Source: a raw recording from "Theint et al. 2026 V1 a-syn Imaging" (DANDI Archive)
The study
The authors inject primary visual cortex (V1) of Thy1-jRGECO1a mice with alpha-synuclein pre-formed fibrils, which seed aggregates, or a control solution, and image the awake mice through a cranial window over the following months.

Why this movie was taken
It is one of many sessions collected to compare spontaneous and visually evoked activity, not a chosen example. This head-fixed mouse was imaged 5 months after injection; the file does not say which injection it got. Field: upper layers of V1. jRGECO1a is a red calcium indicator that brightens in neurons and their processes when they fire; it does not report aggregates. Left: fluorescence, fixed contrast. Right: rise above each pixel's 30th percentile in this clip, 0% (black) to +60% (white), smoothed; its faint flickering grain is photon noise. By protocol, gratings drifting in one of 8 directions were shown to the opposite eye for 1 s, with 3 s of gray screen between; onset times and directions are not in the file. Clip 0-59.6 s, 150 frames, about 0.4 s apart, each averaging 4 raw frames, so faster changes are blurred. Frames were aligned sideways; motion in depth remains and bleaching is uncorrected. Pixels 1.1 µm.

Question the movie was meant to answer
Which structures, if any, change in brightness during grating viewing, when, and how strongly?

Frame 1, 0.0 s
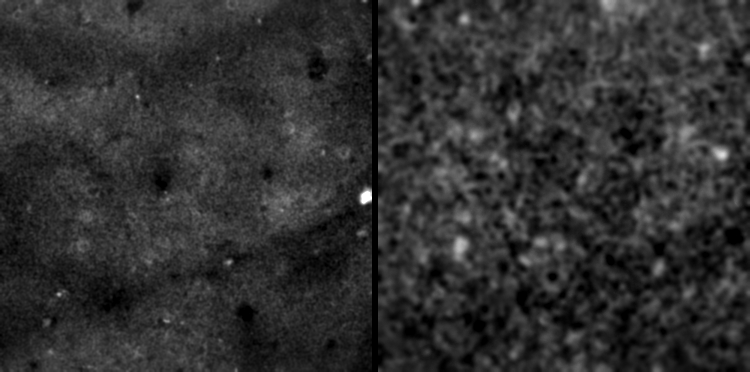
Pyramidal neurons of layer 2/3, together with processes rising from deeper cells, probably supply most of the jRGECO1a signal in this patch of upper V1. In Thy1-jRGECO1a lines, layer 5 neurons usually express more indicator than layer 2/3 [PMC6181368], so layer 5 apical dendrites may contribute much of the dense neuropil. When a neuron fires, calcium enters through voltage-gated channels and binds the indicator, which brightens within a fraction of a second and fades as calcium is pumped out. In mouse V1, many cells prefer particular grating directions, so each stimulus should recruit a different sparse subset, while running or arousal can raise activity more broadly. The session tests how this circuit fires spontaneously and to gratings five months after an injection of unknown type.

The network is moderately active: the neuropil stands about 12% above its own low level across the field. Only a few faint, ring-like cell bodies are visible, as expected when the indicator is kept out of the nucleus; dark round gaps and broad dim bands are probably blood vessels and their shadows. A few soma-sized spots stand higher, the clearest being a ring-shaped neuron above the intensely bright edge body, raised by nearly half, so it has probably just fired. The edge body shows no rise beyond the neuropil's, so its brightness need not mean activity; it could be a calcium-loaded cell or unresponsive fluorescent material. Nothing yet shows whether a grating is on.

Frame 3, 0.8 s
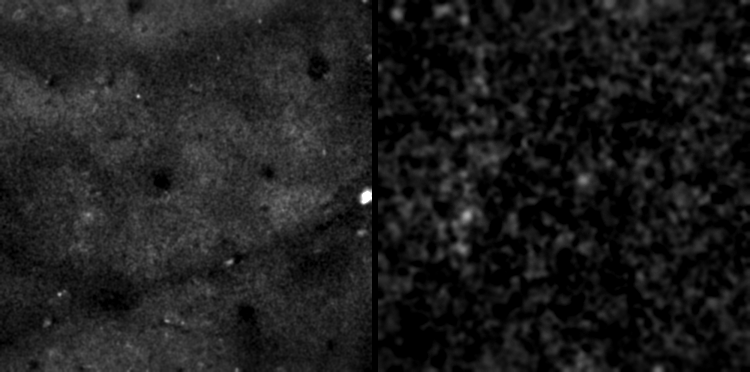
The local network is settling toward a lower calcium level, probably as indicator loaded by earlier activity gives up its calcium. The neuropil's rise over its own baseline drops across nearly the whole field, from about 12% at 0.0 s to 7% at 0.4 s and 4% at 0.8 s. A shared decline suggests the tail of a population event, from a grating or a change in arousal. Ring-like somata also fade from view, but the fine structure keeps its pattern through the fall, so a shift in depth need not be invoked; early bleaching cannot yet be excluded.

Individual cells do not all follow this decline. The ring-shaped neuron above the bright edge body, raised by nearly half at 0.0 s, is down to neuropil-like levels by 0.8 s. A small group on the opposite side, whose brightest member changes, and one site near the centre still stand out in every frame. These few neurons or processes probably fired more recently or are still firing. No new synchronous recruitment marks a grating onset.

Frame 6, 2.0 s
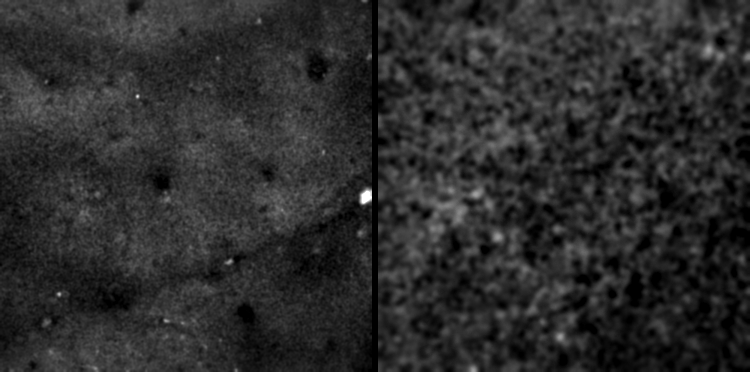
The neuropil reverses its decline and loads calcium again over much of this V1 patch. Its rise over baseline is lowest at 1.2 s, about 2%, climbs by 1.6 s everywhere except the corner below the bright edge body, and reaches 10% by 2.0 s, including that corner weakly. Such a broad, modest rise probably reflects many axons and dendrites receiving shared input, from a grating or from arousal or movement; without onset times, neither can be assigned. This rebound makes bleaching a poor explanation for the earlier fall.

Somata do not drive the change visibly. The ring-shaped neuron stays at neuropil level. The central site has faded by 1.2 s, and the brightest site of the opposite group dims, then is lost by 1.6 s, consistent with indicator unloading after earlier spikes. In that area a short curved process stands out at 1.6 s, replaced by a diffuse bright patch at 2.0 s. The baseline fine structure keeps its pattern, so these are more likely different small processes loading calcium than a new focal plane, although a slight shift cannot be excluded.

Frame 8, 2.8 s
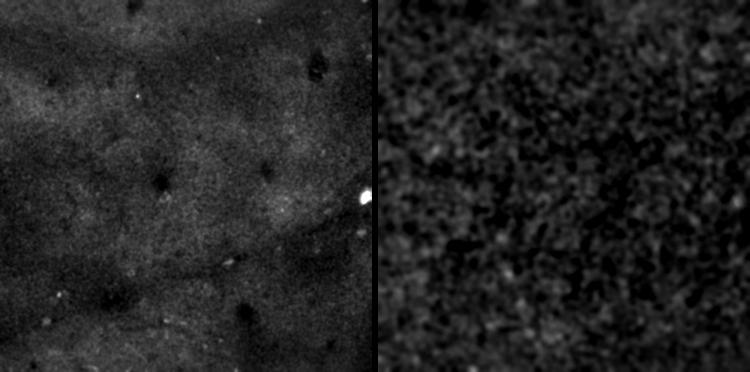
The neuropil's calcium rise proves brief and partly subsides. It falls from about 10% over baseline at 2.0 s to 8% at 2.4 s and 6.5% at 2.8 s, still well above the low point of 1.2 s, and the diffuse patch brightest at 2.0 s is already lost at 2.4 s. Such a fall fits shared input easing while calcium is cleared and jRGECO1a unloads. Gratings come 4 s apart, so the elevations around 0.0 and 2.0 s are unlikely both to be onset responses; spontaneous or movement-related activity probably explains at least one.

Below the lost patch, two small sites do not follow the decline. One stands out at the same place in all three frames; its neighbour is absent at 2.0 s, appears at 2.4 s and dims by 2.8 s. That sequence suggests a local calcium transient, probably in a small soma or a dendrite crossing the plane, rather than network-wide recruitment.

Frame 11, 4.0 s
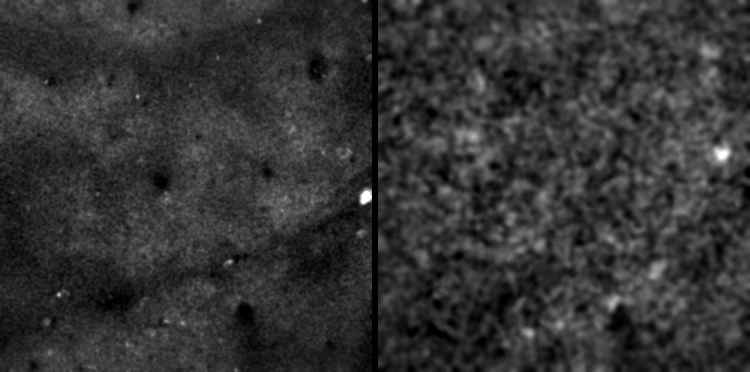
Calcium builds again across this patch of V1, and this time one neuron stands out clearly from the neuropil. The neuropil's rise over baseline begins by 3.2 s and spreads to about 13% at 4.0 s, suggesting that shared input is again driving many axons and dendrites. The ring-shaped neuron above the bright edge body jumps from baseline at 2.8 s to nearly 50% by 3.2 s and over 60% at 3.6 and 4.0 s. Sustained indicator loading from a burst of spikes is the likely cause.

Below the oblique vessel, a beaded line brightens at 3.6 s, then shrinks to a few spots at 4.0 s, one bordering a vessel gap. It is probably a dendrite or axon in the plane, or a row of small processes, loading calcium with the neuron. The tissue's fine structure keeps its pattern while these signals rise, so refocusing is a poor explanation for them.

The elevations near 0 and 4 s, in both the neuropil and this neuron, match the grating interval, but one repeat cannot establish a visual response.

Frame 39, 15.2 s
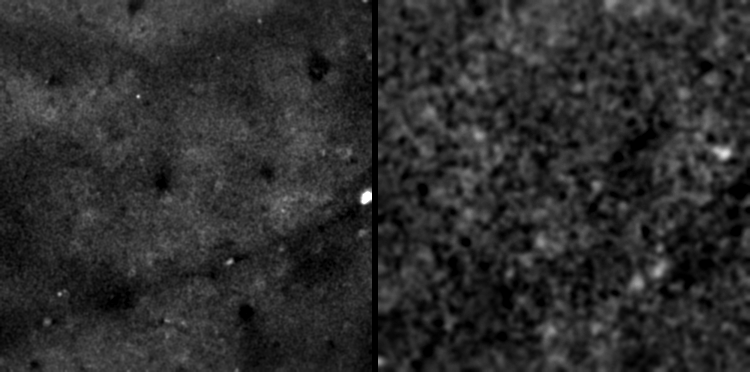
The network falls silent, loads again about 4 s after its last peak, then holds a moderate level from which small groups of cells or processes emerge. The neuropil collapses from 13% over baseline at 4.0 s to about 1% at 4.8 s, climbs to 11–13% from 7.2 to 8.0 s with only a weak rise in the ring-shaped neuron, and sinks again by 8.8 s. It then rises slowly to a plateau of about 8–10% from 11.6 s, and turns upward again at 15.2 s.

Below the oblique vessel, one tiny site stands out at 13.6 s; a larger neighbour joins at 14.8 s, and a second, faint then, strengthens by 15.2 s. They lie along the beaded line seen at 3.6 s, so they may be parts of one dendrite or axon, or separate small cells with shared input. The ring-shaped neuron, at neuropil level from 11.2 to 14.8 s, is bright again at 15.2 s, probably after renewed spiking.

The neuron and the first larger neighbour were also raised at 4.0 s, so the two may be co-active. The neuropil peaks near 0, 4, 8 and 12 s and the neuron's return fit the grating interval, yet without onset times they cannot be called visual.

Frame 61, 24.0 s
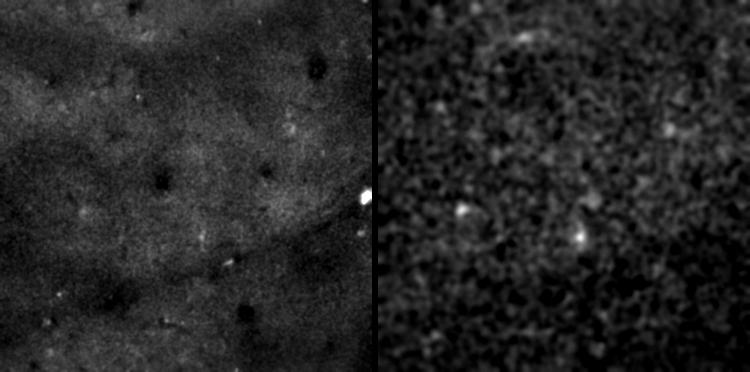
The network reaches its strongest shared response so far, then alternates between near-silence and recovery, with different cells standing out. At 15.6 s the neuropil peaks at about 15% over baseline while the ring-shaped neuron above the bright edge body rises by about 70%. Both fade by 17 s, the neuron more slowly. They rise together again at 19.6–20.0 s and are nearly gone by 20.4 s. Such speed does not require movement in depth: somatic half-decay in anaesthetised Thy1-jRGECO1a mice is 110–180 ms [PMC6181368], and the tissue's fine structure keeps its pattern across the fall.

While the neuropil is low, around 18.8 s and from 20.8 to 22.8 s, a second set becomes active: sites at the upper edge, near the centre and below the vessel on the side opposite the edge body brighten together, by 40–55% at best. These probably are cells or processes firing between the shared events, although slight movement could add to them.

By 23.2 s the neuropil rises again, and at 24.0 s it is raised above the oblique vessel but little below it, which suggests regional input. The ring-shaped neuron responds only weakly this time, while two other compact sites strengthen from 23.6 s. Peaks near 16, 20 and 24 s again match the grating interval, but remain unassigned without onset times.

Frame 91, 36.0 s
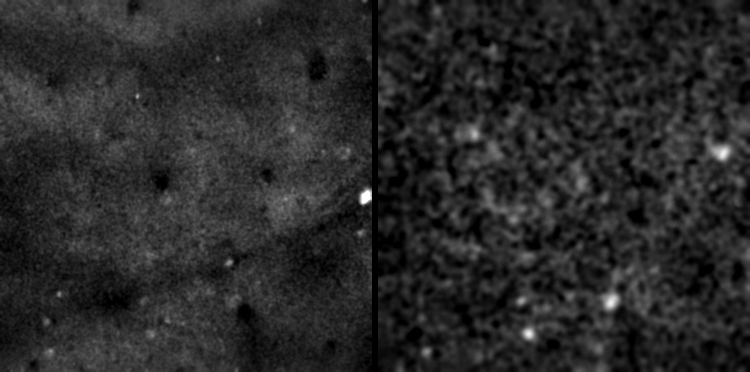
The V1 network passes through two more rounds of loading and silence, then recruits the ring-shaped neuron strongly again. The neuropil falls to about 1% over baseline by 25.2 s, rises near 27.6 s with little change in the neuron, and is silent again at 29.2 s. At 31.2–32.0 s it climbs to about 9% and the neuron above the bright edge body rises by 30–40%. Both then drop, leaving the neuropil almost silent at 32.8 s, its lowest so far. The fine structure keeps its pattern, so the end of shared input and fast indicator unloading explain this fall better than movement in depth.

The recovery from 33.6 s is gradual, as drifting arousal could produce, until the neuropil steps up at 36.0 s. The neuron leads this time: it jumps by over 40% at 35.2 s, while neuropil is still modest, and stays near 57% at 35.6–36.0 s, as repeated spiking could produce. Below the oblique vessel, a pair of small sites appears at 35.6 s and one beside a vessel gap at 36.0 s. The neuron and similarly placed sites were also raised around 4 and 16 s, whereas the two compact sites of 24.0 s are gone. This fits a recurring co-active group distinct from the one at 24 s, and the peaks near 28, 32 and 36 s continue the 4 s spacing.

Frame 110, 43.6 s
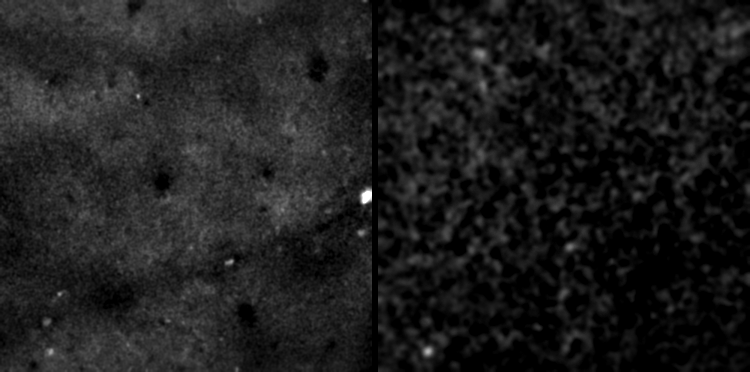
The V1 network falls silent after 36.0 s, then reloads twice without bringing back the ring-shaped neuron. Neuropil and neuron drop together by 36.4 s, the neuron reaching baseline by 37.2 s. Between shared events, at 38.0–38.8 s, a scattered set brightens by 40–60%: a site at the upper edge, one near the centre and others below the oblique vessel, largely the same set that was active around 19 and 21–23 s. They probably fire together when the neuropil is low. Fine structure matches its usual pattern slightly less well in these frames, so a small depth shift may contribute here.

At 39.6–40.0 s the neuropil rises to about 6.5% over baseline, but the ring-shaped neuron stays at neuropil level. A different, partly ring-like soma closer to the field's centre and a compact site beside the oblique vessel are raised instead, and the site at the vessel gap only weakly. By 40.8 s the shared signal has collapsed. The site at the lower edge that persists from 42.0 to 42.4 s, while neuropil is quiet, is probably a local transient. The neuropil recovers modestly by 43.2–43.6 s, again without the neuron and weakly below the vessel near the edge body.

Peaks near 36, 40 and 44 s continue the 4 s spacing, while the neuron joins only some of them, as a direction-selective cell would.

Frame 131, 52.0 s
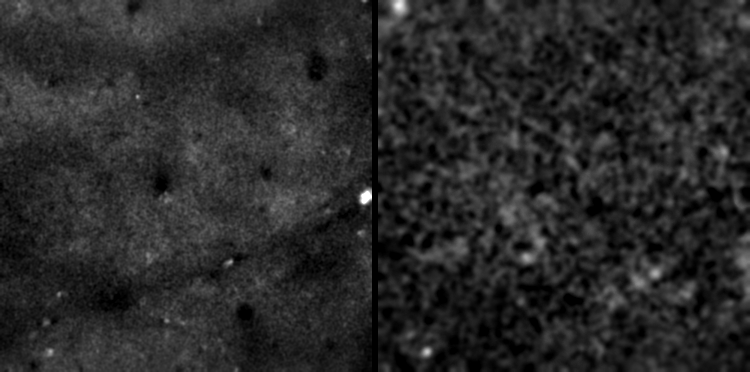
The V1 network peaks and falls silent twice more, then reloads broadly, with the ring-shaped neuron above the bright edge body joining the last two peaks. The neuropil reaches only about 4.5% over baseline at 44.0 s, without the neuron, and is silent by 44.4 s. At 47.6–48.0 s both rise, the neuron by about 35%; the shared signal collapses by 48.4 s and stays low through 50.8 s apart from a slight lift at 49.6 s. During the quiet, one compact site above the oblique vessel, also bright at 46.8 s, persists from 49.6 to 50.4 s, probably a local transient in a small soma or process.

By 51.2 s the neuropil rises across the field and reaches about 9% at 52.0 s, while the neuron is again raised by 30–36%. Patches below the vessel brighten too, near the sites raised around 4, 16 and 36 s, which supports recurring co-activity. The fine structure keeps its pattern, so a return to one particular depth is a weak alternative.

The peaks near 44, 48 and 52 s again fit a 4 s cycle, strengthening the case for grating-related input without proving it. Arousal or stimulus-linked movement could share that rhythm.

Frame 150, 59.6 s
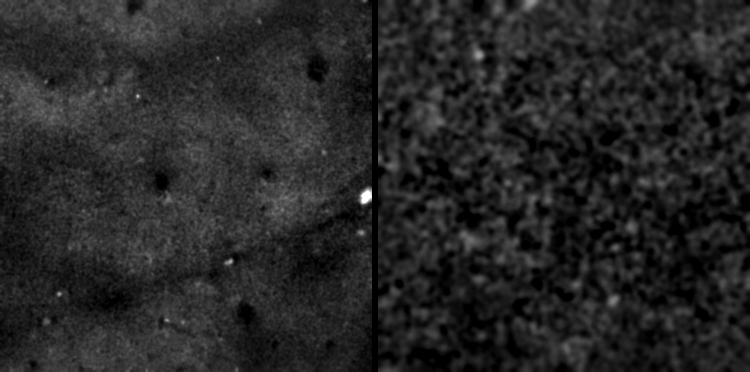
The V1 network repeats its cycle of shared calcium loading, near-silence and recovery. The neuropil falls by 52.4 s, reaches about 10% over baseline at 55.6–56.0 s, drops by 56.4 s, stays low through 58.8 s, then rises to about 7% at 59.2 s and holds at 59.6 s. At the 56.0 s high it is strongest in a band above the oblique vessel and weak below it, suggesting regional input. One compact site below the vessel, also raised at 52.0 s, is bright at 56.0 s and lost by 56.8 s, probably a recurring transient. Small patches above the vessel outlast the fall, probably cells or processes unloading calcium more slowly.

The ring-shaped neuron joins the 56 s event modestly, rising by about 30% at 55.6 s, but at 59.2–59.6 s it stays near the neuropil level. Its baseline brightness is kept and the tissue's fine structure is unchanged, so this is probably selective silence, not loss of focus.

Every shared rise in the last half-minute has come close to a multiple of 4 s, and the neuron's transients fall on the same beat while skipping some of them. That makes grating-driven input likely for both, and direction or orientation preference a plausible reason for the skips. Grating-linked arousal or brain movement remains possible.

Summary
Visual input to V1 drives spikes that let calcium into neurons and their processes. jRGECO1a brightens as it binds this calcium, then fades as the cells clear it. The neuropil of this patch loads calcium in all sixteen 4 s slots, near 0, 4, 8, 12, 16, 20, 24, 28, 32, 36, 40, 44, 48, 52, 56 and 60 s. On average it is raised for about 1.2 s of each cycle, then falls within 0.4–0.8 s. Its level between peaks sinks by roughly 6% over the minute, from bleaching or changing arousal. The ring-shaped neuron above the bright edge body produces the clearest transients, lasting roughly 1–1.6 s on the same beat. They are strongest near 4, 15.6 and 35.6 s, intermediate near 0, 20, 32, 47.6 and 51.5 s, weaker near 8, 24 and 56 s, and negligible near 12, 28, 40, 44 and 60 s. Fine structure stays stable apart from a slight change at 38.0–38.8 s, so the neuron's absences are probably selective silence.

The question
The movie answers partly. The ring-shaped neuron rises by up to about 60–75%, while the neuropil rises by only about 3–11% (mean 6%) above its level between peaks. A few small somata or processes below the oblique vessel also brighten on the beat, for example at 4.0, 15.2 and 36.0 s. The network is quietest between peaks, as at 4.8, 38.8 and 41.2 s. The 4 s rhythm matches the grating cycle and recurs in another grating session of this mouse, but is not detectable in its black-screen session three months later, so visual driving is likely for the neuropil and the neuron. Missing onset times prevent proof, measurement of latency, or assignment of directions. Stimulus-locked movement or arousal could contribute. Light leaking from the screen is unlikely: it should add equally everywhere, but the rise scales with local fluorescence and one cell skips slots. The injection's effect cannot be judged.

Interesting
1. The neuron's strong and weak slots repeat after 32 s, which is eight 4 s trials (correlation 0.88 over eight pairs), and less exactly after 16 s (0.62); 8 and 24 s apart they are opposite. If directions advanced in fixed 45° steps, the cell would be orientation-tuned, responding to opposite directions and not to those at right angles. Moderate confidence in the repeat, low in the tuning, since the order is unknown. Stimulus logs and more repeats would test it.

2. Different sites keep different company. Several below the vessel rise with this neuron, whereas a compact site far across the field is weakly raised at 11.6, 43.6 and 59.6 s, when the neuron is silent. Another set, at the upper edge, near the centre and below the vessel opposite the edge body, brightens together around 19, 21–23 and 38 s, between neuropil peaks. These may be groups with different preferences, or cells active during gray screen. Low confidence, because slight depth shifts could reveal them; trial-averaged tuning and depth-corrected imaging would test it.

3. The edge body stays intensely bright without obvious transients. It may be an unhealthy, calcium-loaded cell, autofluorescent material, or unresponsive indicator, since jRGECO1a accumulates in lysosomes in Thy1 lines [PMC6181368]. Low confidence, because saturation could hide changes; unsaturated imaging, spectral measurement and histology would separate these.

